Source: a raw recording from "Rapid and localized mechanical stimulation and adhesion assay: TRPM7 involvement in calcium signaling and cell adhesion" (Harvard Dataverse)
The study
The authors vibrate the gel beside cultured human umbilical vein endothelial cells (HUVECs) with a glass probe and measure calcium. One series varies the gel coating; another compares TRPM7 siRNA with non-targeting siRNA.

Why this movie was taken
It is one of many recordings collected to compare calcium across conditions, not chosen for what it shows. Here the 20 kPa polyacrylamide gel has 5% of the normal fibronectin and no crosslinker ("Low Fn"); no siRNA, from the file name. Left: DIC. Right: same field, YPet/ECFP ratio of the Cameleon calcium sensor (blue <=1.5, cyan 2.0, green 2.7, yellow 3.7, red >=5; higher means more calcium). Brightness follows sensor fluorescence; colour in dim areas is unreliable. 40x widefield, 37 °C, no scale bar; about 0.4 µm per pixel, inferred. 19 unevenly spaced frames over 445 s: 1-5 every 30 s (0-120 s); a gap to 217 s containing the stimulus; 6-13 every 5-10 s (217-265 s); 14-19 every 30 s. The vibration (about 207 Hz, probe about 6 µm from the cell edge) is not filmed, its exact time within the gap is not given, and the probe's position is not logged. No bleach or drift correction.

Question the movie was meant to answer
Does the calcium ratio of a cell on this coating differ before and after the vibration and, if so, where and for how long?

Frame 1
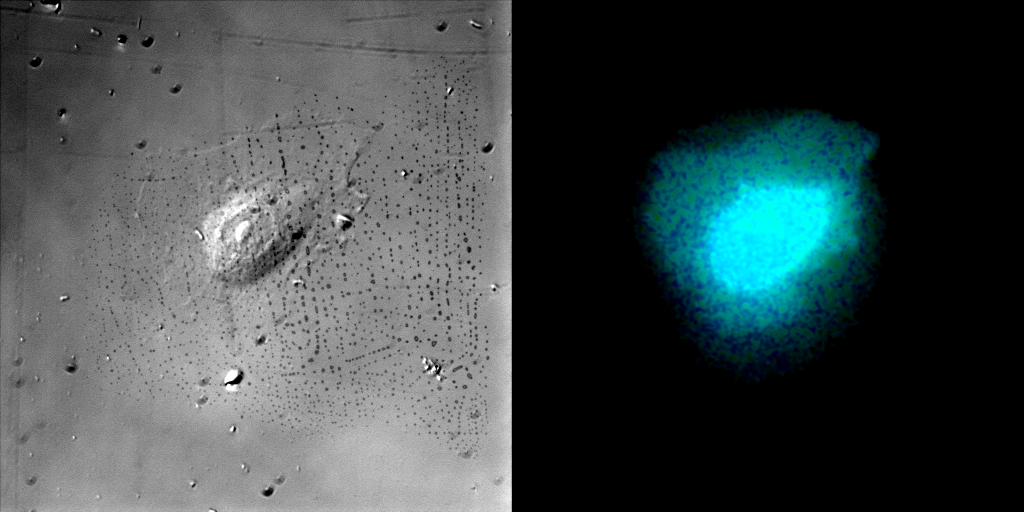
This is a single human endothelial cell, of the type that lines blood vessels and normally senses force through its contacts with the matrix. Integrins grip fibronectin and link it to the actin cytoskeleton, so a tug on the gel can reach the membrane and cytoskeleton. In other work, such force opens mechanosensitive channels, TRPM7 being this study's candidate, and calcium enters or is released from the endoplasmic reticulum; pumps then clear it. Cameleon reports this because calcium-bound calmodulin folds onto its partner peptide, bringing ECFP and YPet closer and raising the ratio. With only 5% of the usual fibronectin, the experiment asks whether sparse adhesion still transmits the vibration as a calcium signal.

Before stimulation the cell appears to be at rest: the ratio is near 2.0 across the thick cell body, with no hot spot or wave, although one frame cannot exclude slow oscillation. DIC shows a raised body, with a probable nucleus and nucleolus, surrounded by a very thin skirt. The sensor fills this broad skirt too, so the cell has spread despite the scarce ligand, perhaps helped by serum or self-secreted matrix. The skirt is dim because it is thin and holds little sensor, so its speckled ratios are not evidence of local calcium differences.

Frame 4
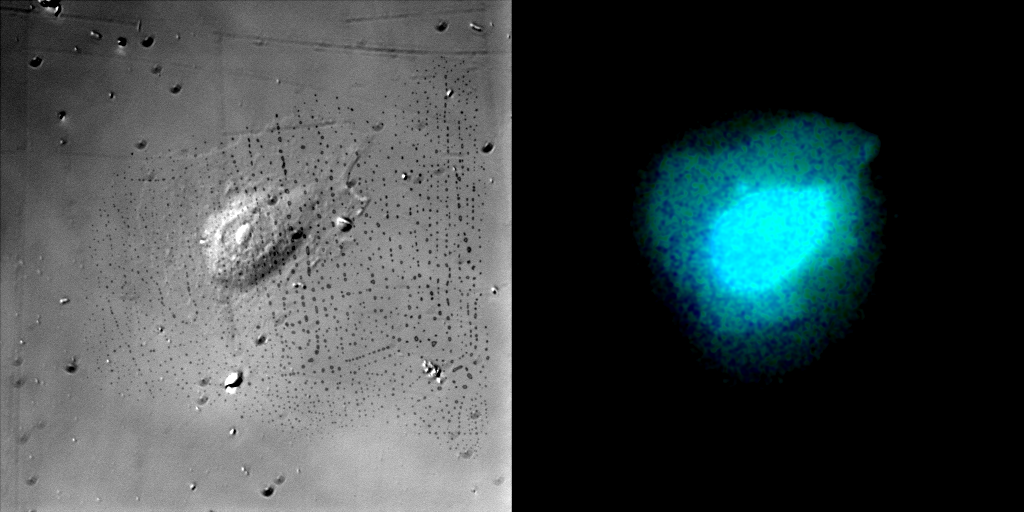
The endothelial cell holds calcium steady at its resting level. The ratio over the thick body stays close to 2.0 in all four frames, with no spike, wave or spreading hot spot. Part of the body reads very slightly lower in the later frames, but that is too small to call a calcium fall, and uncorrected bleaching or drift could produce it. By the recording schedule this fourth frame falls at about 90 s, not 74 s, still before the vibration.

A stable level probably means that leak into the cytosol is being balanced by the pumps that export calcium or return it to the endoplasmic reticulum. This weakens the earlier worry about slow oscillation, although a brief transient between samples 30 s apart could be missed. The spread outline and cell body also hold their shape, so the sparse adhesions are keeping the cell attached without obvious retraction. That gives a quiet baseline for the later comparison, but does not yet show whether these contacts transmit force.

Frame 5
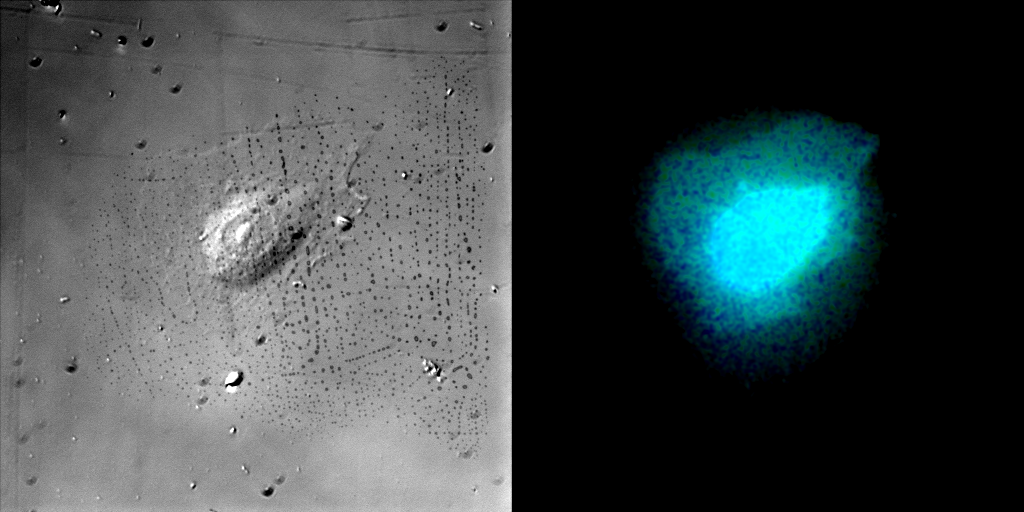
The endothelial cell is still at rest in the last sample before the vibration; by the recording schedule, this fifth frame falls at about 120 s. The ratio over the thick body stays close to 2.0, with no wave or local rise. One flank of the body again reads slightly lower, but this remains within what bleaching, drift or a small focus change could produce, so it is not evidence that the cell is clearing calcium.

The skirt keeps its outline, including its pointed corner, so the cell is neither spreading nor withdrawing overall. Its faint margin just beyond that flank, until now a nearly continuous arc, looks a little broken, with a few short spikes at one end. This is probably ordinary actin turnover or weakly held adhesions letting go here and there, and calcium stays flat while it happens. Baseline calcium is therefore steady at this sampling, so a later change must clearly exceed this small drift to count as a response.

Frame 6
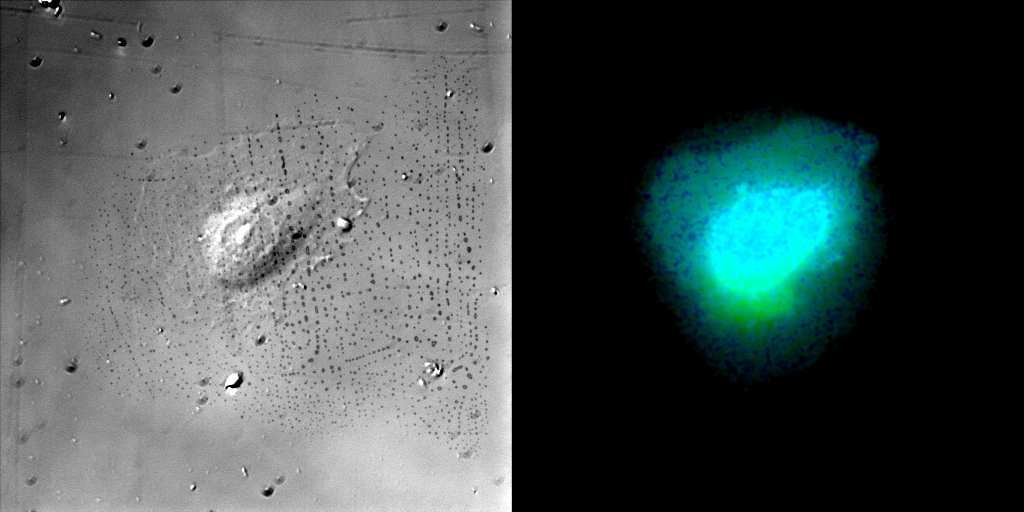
The endothelial cell now has a local calcium elevation, the first change clearly beyond its baseline drift. This sixth frame falls at about 217 s, not 124 s, so it is the first sample after the vibration. Cameleon averages about 2.3 in a coherent patch where one flank of the thick body meets the skirt, peaking near 2.5 against about 1.95 there before, and grades back to about 2.0 across the body. The far side of the body is no higher, perhaps slightly lower.

Calcium is probably entering or leaving the endoplasmic reticulum near that flank faster than pumps and buffers can remove it, which would keep it local. In earlier work with this device on fully coated gels, a fifth of cells responded only locally, near the probe, and imaging resumed as soon as vibration was triggered (PMC3203865). That timing fits a response caught early, though a spontaneous event remains possible and the probe's position is not known.

The skirt has also changed beside the same flank. Its smooth margin is now serrated, with spikes like retraction fibres, and the sensor that formed an even shelf there is gathered into a fold against the body. The cell is probably losing some adhesions and drawing that edge in; a slight focus shift sharpens the DIC texture but would not explain the fold. The rest of the cell stays spread.

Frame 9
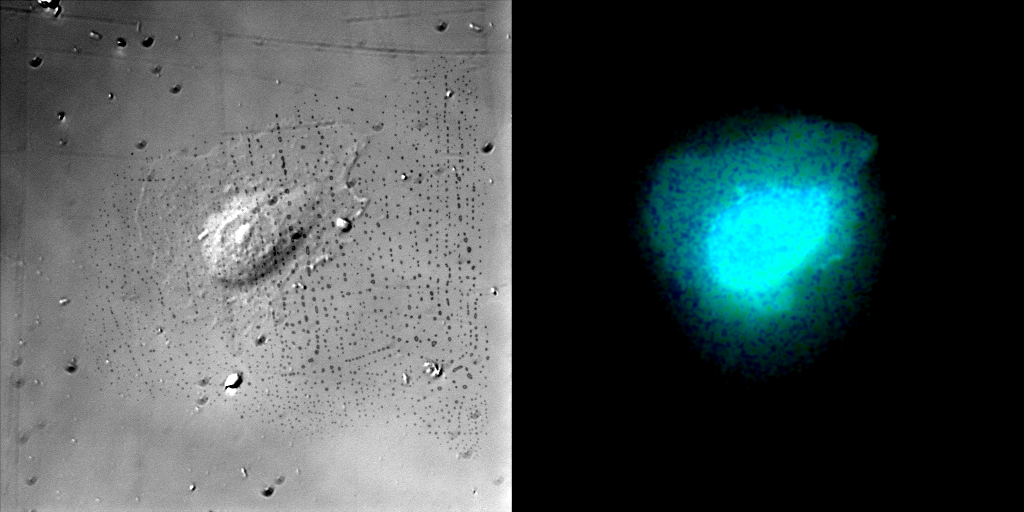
The endothelial cell goes through most of a small, local calcium transient. By the recording schedule, these frames run from 217 s to 237 s. The elevation first grows: 5 s after the previous frame the strongly raised area is more than twice as large and has spread about 10 µm around the flank, with Cameleon peaking near 2.6. It then fades fast, with a little under half of the flank's rise left at 227 s and about a fifth at 237 s, when the body is back to about 2.0. The far side of the body changes little. Averaged over wide areas, the skirt next to the flank rises by about 6% and the far skirt by only 2-3%, part of which could be glare from the thick body.

Because calcium was still rising after 217 s, this was not simply the tail of a larger response, and the fast return fits a real transient better than bleaching or drift. A brief influx or store release probably outpaced removal, then stopped while pumps and buffers cleared the excess. Its limited spread suggests it never recruited enough neighbouring release sites for a cell-wide wave; in HUVECs given the same kind of stimulus, blocking phospholipase C or emptying the stores also left mainly local responses (PMC3203865).

The skirt margin beside the flank stays serrated and its sensor border moves inward by about 1 µm, while the other margins hold. Part of that shift may be the sensor dimming as calcium falls, but a local withdrawal is probable.

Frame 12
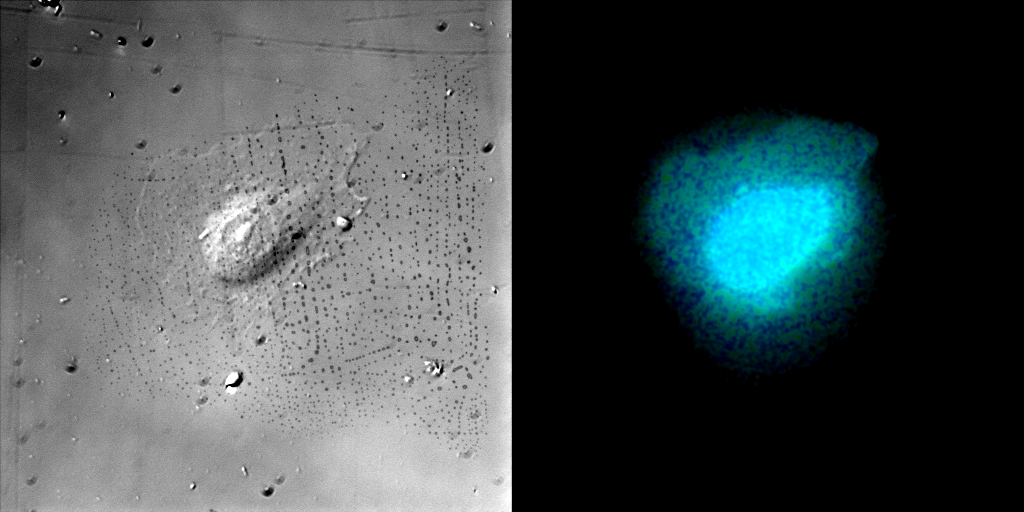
The endothelial cell finishes clearing its calcium and then holds a low, steady level, while one part of its skirt keeps withdrawing. These frames run from 237 s to 257 s on the recording schedule. Cameleon over the thick body slips from about 2.0 to just under it within the first 7 s, then stays nearly flat for the next two samples, so the transient had not quite ended at the previous note. The flank where calcium rose settles too, staying only marginally above the body's centre, and no second rise or wave follows.

A quick fall followed by a plateau fits pumps returning calcium to the endoplasmic reticulum or exporting it until leak and removal balance again. The level is 1-2% below the pre-stimulus one. A brief pump overshoot could do that, but uncorrected bleaching, drift or focus could too, so I would not call it a real undershoot. The absence of a repeat argues against regular oscillation on this short timescale.

Beside the responding flank the skirt's sensor border moves in by almost another micrometre although calcium there is back at rest, so dimming of the sensor no longer explains it. That edge is probably being pulled in by actomyosin or is losing weak adhesions; elsewhere the cell stays spread.

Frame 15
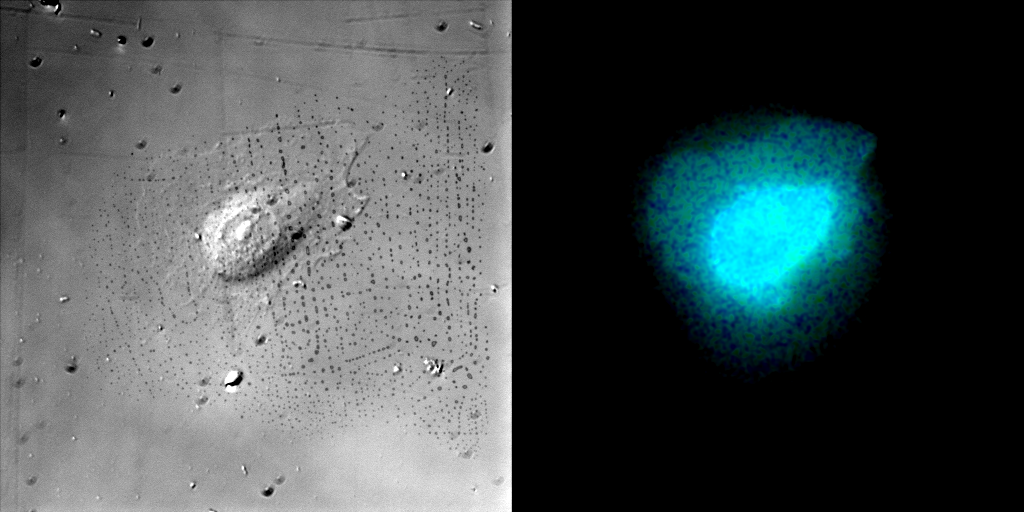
The endothelial cell keeps calcium near its resting level for about another minute: these frames run from 257 s to 325 s on the recording schedule. Cameleon over the thick body edges up from just under 2.0 to about 2.0 by 295 s and then stays there. The rise is shared across the body, without a focus at the flank that responded earlier, so it is not a second transient.

Leak into the cytosol and removal by pumps are probably back in balance. Steady bleaching alone would not readily explain a dip that reverses; a brief pump undershoot remains possible, but a focus change fits equally well because the body and nuclear outline also look slightly different in DIC.

The skirt beside that flank withdraws by about another micrometre while calcium stays flat, leaving spikes on the gel, and a bright fold gathers against the body. The retraction is therefore outlasting the calcium transient, as a slower cytoskeletal or adhesion change would. The other adhesions still hold the cell spread, and no delayed or sustained calcium response has appeared.

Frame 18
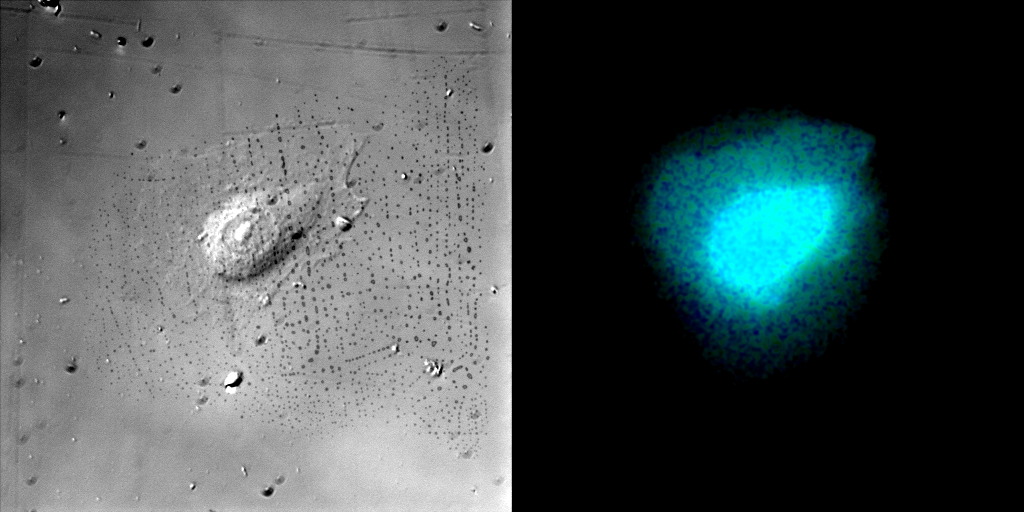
The endothelial cell stays at its resting calcium level for another 90 s or so; on the recording schedule these frames run from about 325 s to 415 s. Cameleon over the thick body remains close to 2.0, and the tiny differences between samples are no larger than the baseline drift. The flank that responded earlier shows no second rise. A brief transient between samples 30 s apart could still be missed.

Pumps and leak are probably still in balance. The lack of a lasting plateau suggests that the small transient did not trigger sustained calcium entry, such as the store-operated influx that follows strong store depletion in other endothelial work. It does not tell us whether the transient came from influx or from the stores, or whether the vibration caused it.

The skirt beside that flank is still serrated, but its withdrawal has slowed to less than half a micrometre over these frames, and the corner of the skirt also draws in slightly. The pull on that edge and its remaining adhesions are probably coming into balance, and the cell stays attached.

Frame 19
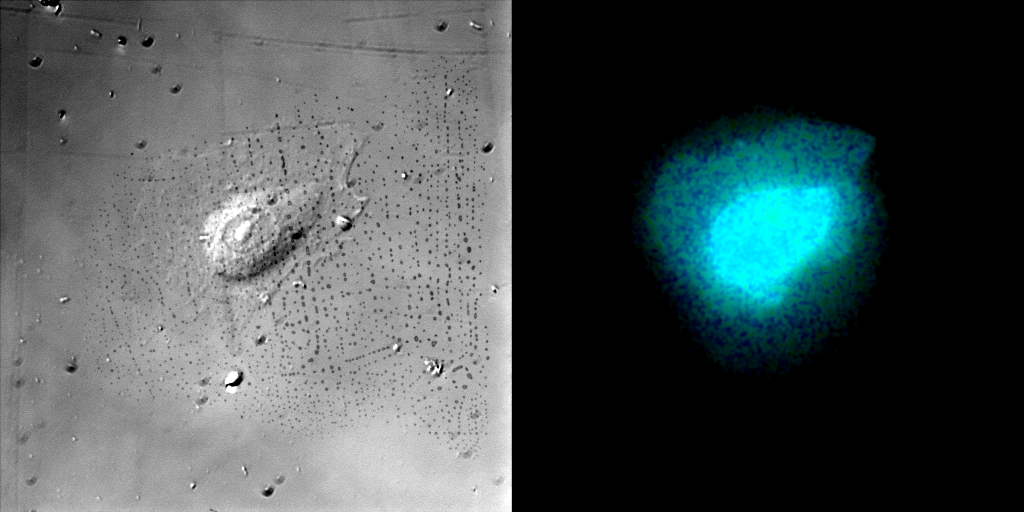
The endothelial cell ends the recording with calcium at rest: over the last 30 s Cameleon stays close to 2.0 across the thick body, and the flank that responded earlier shows no new rise. Removal by pumps is probably still matching leak. The skirt beside that flank has nearly stopped moving, with its sensor border almost 4 µm further in than at 217 s and a bright fold against the body, while the adhesions elsewhere still hold the cell spread.

Calcium therefore differed from baseline only briefly, as a rise to about 2.5 at one flank that was already present at 217 s, peaked at about 222 s and was gone by 244 s, followed by more than three minutes without a lasting change in the body. The edge change lasted far longer, and it is local to the same flank. Whether calcium, the vibration or weak adhesion caused it cannot be told here. Weak integrin linkage may have kept the calcium response small, and a spontaneous event remains possible; testing either idea needs fully coated and unstimulated cells.

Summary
This endothelial cell holds cytosolic calcium low by matching leak with removal by pumps, while integrin contacts with sparse fibronectin keep it attached. In earlier work with this kind of device, vibration opened stretch-activated channels and then released stored calcium, giving cell-wide responses in 80% of fully coated HUVECs and local ones in 20% (PMC3203865). From 0 to 120 s Cameleon stayed near 2.0 across the thick body. In the first sample after the vibration gap, at 217 s, calcium was raised to about 2.5 at one flank where the body meets the thin skirt. It spread about 10 µm around that flank by 222 s, peaking near 2.6, had more than half faded by 227 s and was gone by 244 s. The body dipped 1-2% below its baseline, regained it by 295 s and stayed there to 445 s. Influx or store release probably outpaced removal briefly without recruiting a cell-wide wave. Beside the same flank the skirt's smooth margin became serrated across the gap, and its sensor border then drew in by almost 4 µm, mostly by 325 s, while the rest of the cell stayed spread.

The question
Yes for the difference, only partly for its cause. Calcium differed from baseline at one flank of the body from 217 s to about 237 s; the opposite side of the body changed little. Frames 1-5 (0-120 s) give the steady baseline, frames 6-8 the rise and its fading, frame 9 a small remnant, and frames 10-19 the return without a lasting change. Imaging resumed right after the vibration, and calcium was still rising at 222 s, so a large earlier response is unlikely, though the onset is unfilmed. Another low-fibronectin cell on the same dish gave a larger local rise, above 4, that took about a minute to fade; a fully coated cell rose across its whole body; one low-fibronectin and one uncoated cell showed no clear response. In the cells that responded, the rise was present in the first sample after the gap and absent before it, which favours the vibration as the cause here. Without the probe's position or an unstimulated control, this movie alone cannot prove it. The dim skirt can be judged only as broad averages: about 6% up next to the flank and 2-3% on the far side.

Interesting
The calcium rise stayed at one flank beside the thick body. This could reflect clustered endoplasmic reticulum release sites or local influx with strong buffering. I am fairly sure of the confinement, but not of the source. Faster imaging with an endoplasmic reticulum marker, comparing calcium-free medium with store depletion, would help separate them.

The skirt withdrew only beside the flank where calcium rose, and went on withdrawing after calcium was back at rest. Calcium-driven actomyosin contraction or adhesions broken by the vibration could both explain it. The local withdrawal is clear, its cause a guess: the margin was already slightly broken at 120 s, and another low-fibronectin cell shrank steadily with no calcium rise. LifeAct and paxillin imaging, with calcium buffering or a myosin inhibitor, could test it.

The cell kept a broad skirt on only 5% of normal fibronectin. Secreted or serum matrix may supplement the coating. The spreading is clear, its cause a guess. Fibronectin staining, serum-free plating and integrin-blocking antibodies could test this.

